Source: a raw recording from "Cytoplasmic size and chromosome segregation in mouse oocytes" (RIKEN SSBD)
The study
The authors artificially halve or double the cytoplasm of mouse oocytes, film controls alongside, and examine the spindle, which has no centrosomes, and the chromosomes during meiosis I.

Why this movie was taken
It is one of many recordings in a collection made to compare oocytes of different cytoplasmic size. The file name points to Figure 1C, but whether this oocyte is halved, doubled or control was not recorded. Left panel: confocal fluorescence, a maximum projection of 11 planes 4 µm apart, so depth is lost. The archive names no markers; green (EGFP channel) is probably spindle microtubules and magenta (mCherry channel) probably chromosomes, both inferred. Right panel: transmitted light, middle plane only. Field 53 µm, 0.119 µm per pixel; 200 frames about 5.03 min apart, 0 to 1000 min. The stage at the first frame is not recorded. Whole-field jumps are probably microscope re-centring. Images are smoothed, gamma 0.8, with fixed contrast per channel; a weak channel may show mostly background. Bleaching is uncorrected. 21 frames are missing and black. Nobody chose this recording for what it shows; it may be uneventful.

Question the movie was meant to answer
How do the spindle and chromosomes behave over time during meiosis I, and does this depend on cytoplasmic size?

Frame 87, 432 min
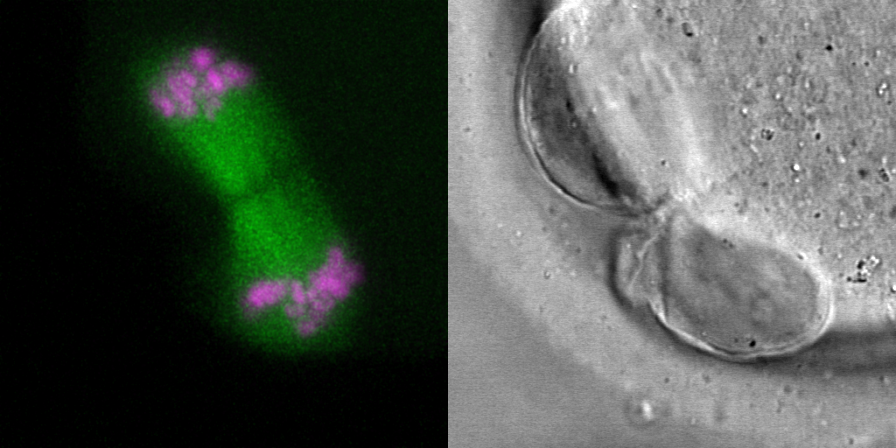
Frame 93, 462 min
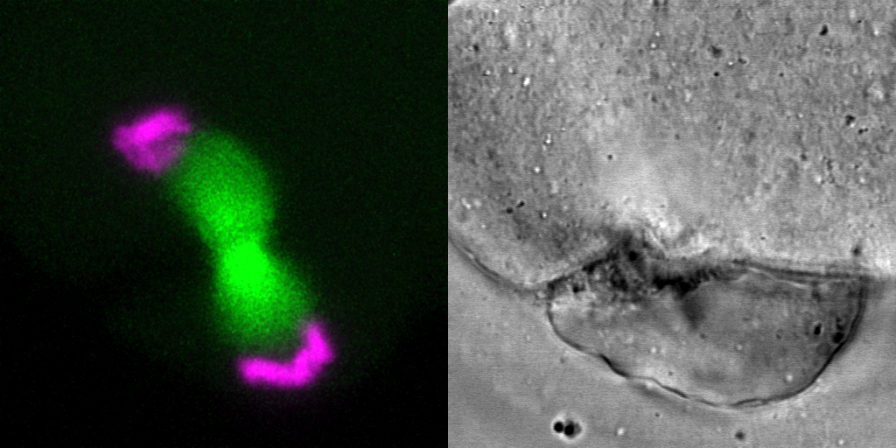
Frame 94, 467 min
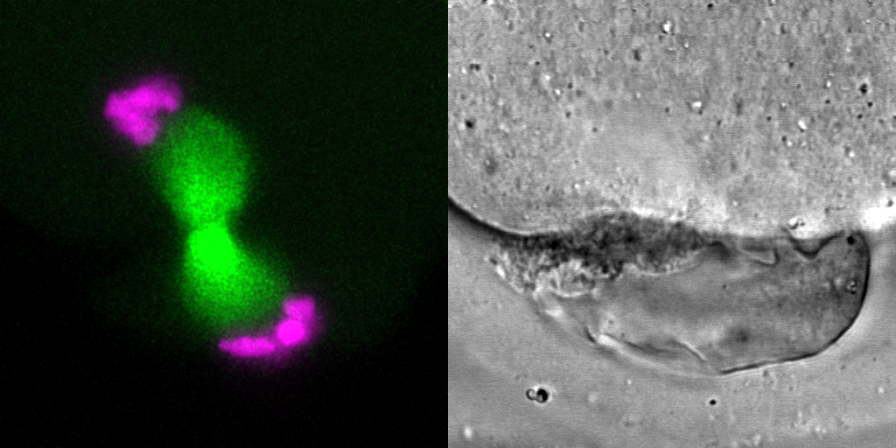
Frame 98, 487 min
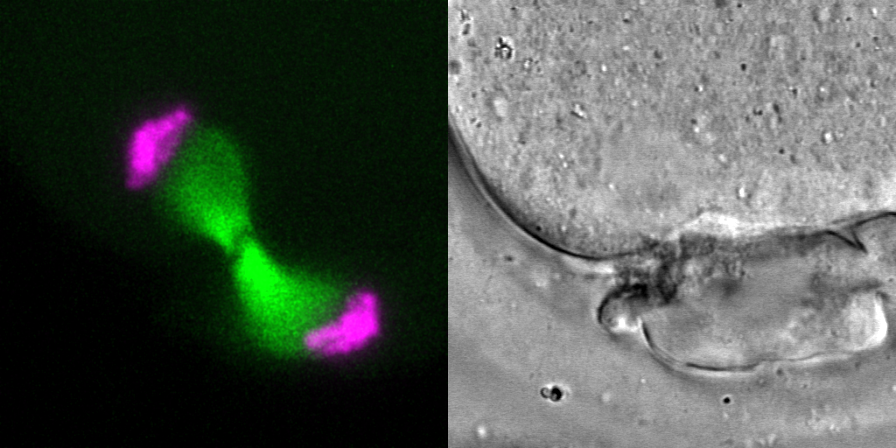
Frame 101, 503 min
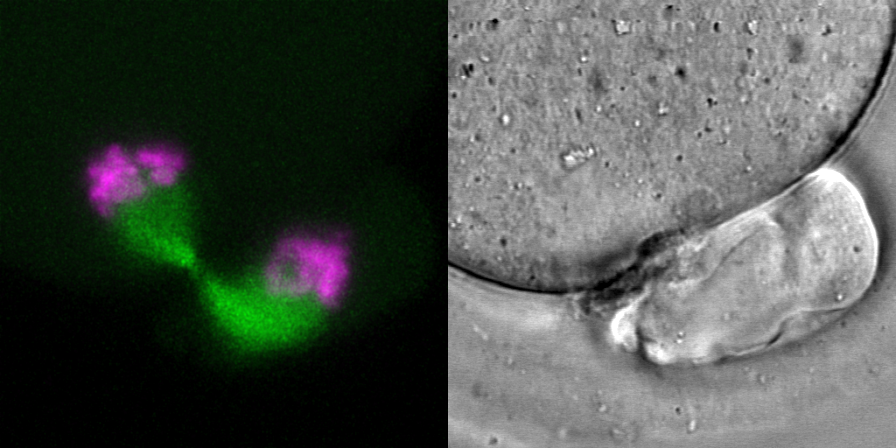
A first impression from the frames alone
The cytokinetic furrow pinches the midzone, appears to relax, then closes after the spindle has turned. At 432 min, within about 5 min of homologue separation, the midzone is already an hourglass and transmitted light shows a deep furrow. At 452 min the midzone looks broader, a bent band nicked mainly on its concave side. It is hourglass-shaped again at 462 min, once the spindle crosses the egg–polar body boundary steeply. The waist then falls steadily from about 5.5 µm (467 min) to 1.5 µm (503 min). The notes treat ingression as one process. An early furrow that yields while the spindle reorients and then commits could let the egg correct a badly oriented division. Inference: the first furrow may be a cortical RhoA response and the second a complete contractile ring. Tilt in depth could also change the apparent waist.

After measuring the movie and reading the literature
Dividing egg pinches twice in outline, probably without relaxing
In one mouse egg dividing with its spindle lying along the surface, the spindle's narrow waist faded and then returned, mainly because its two halves thinned and then one of two surface bulges was lost, with no firm sign that the first furrow let go.

The decisive test of this finding, a waist measured in depth, cannot be made here: the fluorescence is a maximum projection of planes 4 um apart, and projection with brightening could produce the small widening that remains. The full sequence of hourglass, band and hourglass occurs in 1 of 4 divisions.

In this oocyte the anaphase I spindle lies along the cortex. Five minutes after the chromosome sets part, two protrusions stand over them with a cleft between. The outline then changes as the first reader said: the waist-to-lobe ratio goes from 0.76 at 432 min to 0.94 at 452 and back to 0.73 at 462. But the waist itself does not widen from 432 to 452 min at four of five thresholds; at half-median it goes from 9.4 to 7.9 um, while the lobes thin from 12.4 to 8.4 um. The hourglass fades largely because the lobes become as narrow as the waist. From 462 min the waist closes steadily to 1.8 um at 503 min.

Some measurements go the other way. The waist swells 8-16% from 437 to 457 min at every threshold, also after straightening the spindle. At the fixed level 40 it rises from 432 min. After correction for bend, the notches on both sides shrink from 2.1 (outside) and 1.5 um (egg-facing) at 432 min to 0.7 and 0.0 at 457, and return as 0.9 and 2.0 at 462. My first view, that the early pinch of the spindle was one-sided, therefore holds only for the membrane cleft seen in the middle plane, not for the spindle outline at 432 min. Partial yielding stays possible, at about one in ten.

Between 457 and 462 min one protrusion leaves the middle plane and the egg/polar-body boundary swings, by eye, while the chromosome axis hardly turns in the image. How this happens is unseen at 5-min spacing.

All three other movies end with a two-sided waist. Two show twin protrusions early; none shows the fading hourglass, though one has a gap of four frames and one was judged by eye only.

The order of events is known. In meiosis II a unilateral furrow precedes rotation and bilateral furrowing, and a RhoA hemi-ring stays open until rotation ends as one protrusion collapses. In meiosis I, non-perpendicular spindles furrow early at the near cortex only. The reader's RhoA-then-ring inference matches that work but nothing here images RhoA, actin or myosin. What is left is one first-division example and an unexplained small swelling. The source paper could not be opened; its abstract does not mention furrowing.

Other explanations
1) Real partial relaxation of a first constriction, then re-ingression (about 0.12). For: both bend-corrected notches shrink 432-457 (2.1/1.5 -> 0.7/0.0 um), widening at all thresholds 437-457, and some thresholds even from 432. Against: the outer membrane cleft is still visible at 457 min; most thresholds fall from 432 to 452; lobe thinning alone lowers notch depth.
2) Projection and brightness explain the residual widening (about 0.6 as a contributor). Maximum projection of 4-um planes; median intensity 70 -> 125 from 432 to 457 min; rolling of a non-round cross-section changes apparent width. Against: widening remains at intensity-relative thresholds. Not testable without the stack.
3) The 432-min hourglass is the spindle's own anaphase shape, not a furrow effect (about 0.3). For: notches on both sides at .7median already at 427 min (1.6/1.2 um), with no membrane furrow then. Against: a membrane cleft meets the outer notch at 432.
4) Saturation or recentring (<0.05): saturation 0% through 457 min, at most 0.77% later; translation cannot change width.

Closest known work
Nearest: PMC3179692 (opened, passages; mouse MII): unilateral furrow over the midzone, spindle rotation with cap protrusion, then bilateral furrows. Same order; differs in division, and does not in those passages describe a fading hourglass.
PMC8448345 (opened, passages; mouse MII): two protrusions, central invagination, one protrusion collapses, RhoA hemi-ring 'remained open until the end of spindle rotation, after which it closed around the central spindle'. Same two-stage picture with mechanism; differs in division and reporters of cortex.
PMC6168559 (opened; mouse MI): non-perpendicular spindles furrow about 10 min earlier and at the near cortex only when off-centre (n=11); in n=13 one pole anchors, furrowing is delayed and division is asymmetric. Same division; caption of Fig. 8d, f fits parts of this. Differs: here early furrowing with twin protrusions still ends in a small polar body.
PMC7341875 (opened, keyword find only): no match returned.
LEFT AS NEW: one MI example of early furrowing plus rescue to a polar body, and an unexplained 8-16% swelling of the projected waist.

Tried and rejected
Rejected claim: that the second pinch is first-time ingression on the egg-facing side. Bend-corrected straightening found an egg-facing notch at 432 min. First chord-based cut failed (zero-length chords) and was replaced. Growth of total microtubule signal as the cause of widening: total green flat at 2.1-2.4e6, 432-467 min. Chromosome-spread scan was used only to pick frames and mislocated the L25 division, corrected in checks. Not run: three-dimensional waist (no stacks), optical flow for egg rotation, L25 widths. Literature search for furrow regression and re-ingression: no match in returned titles or abstracts.

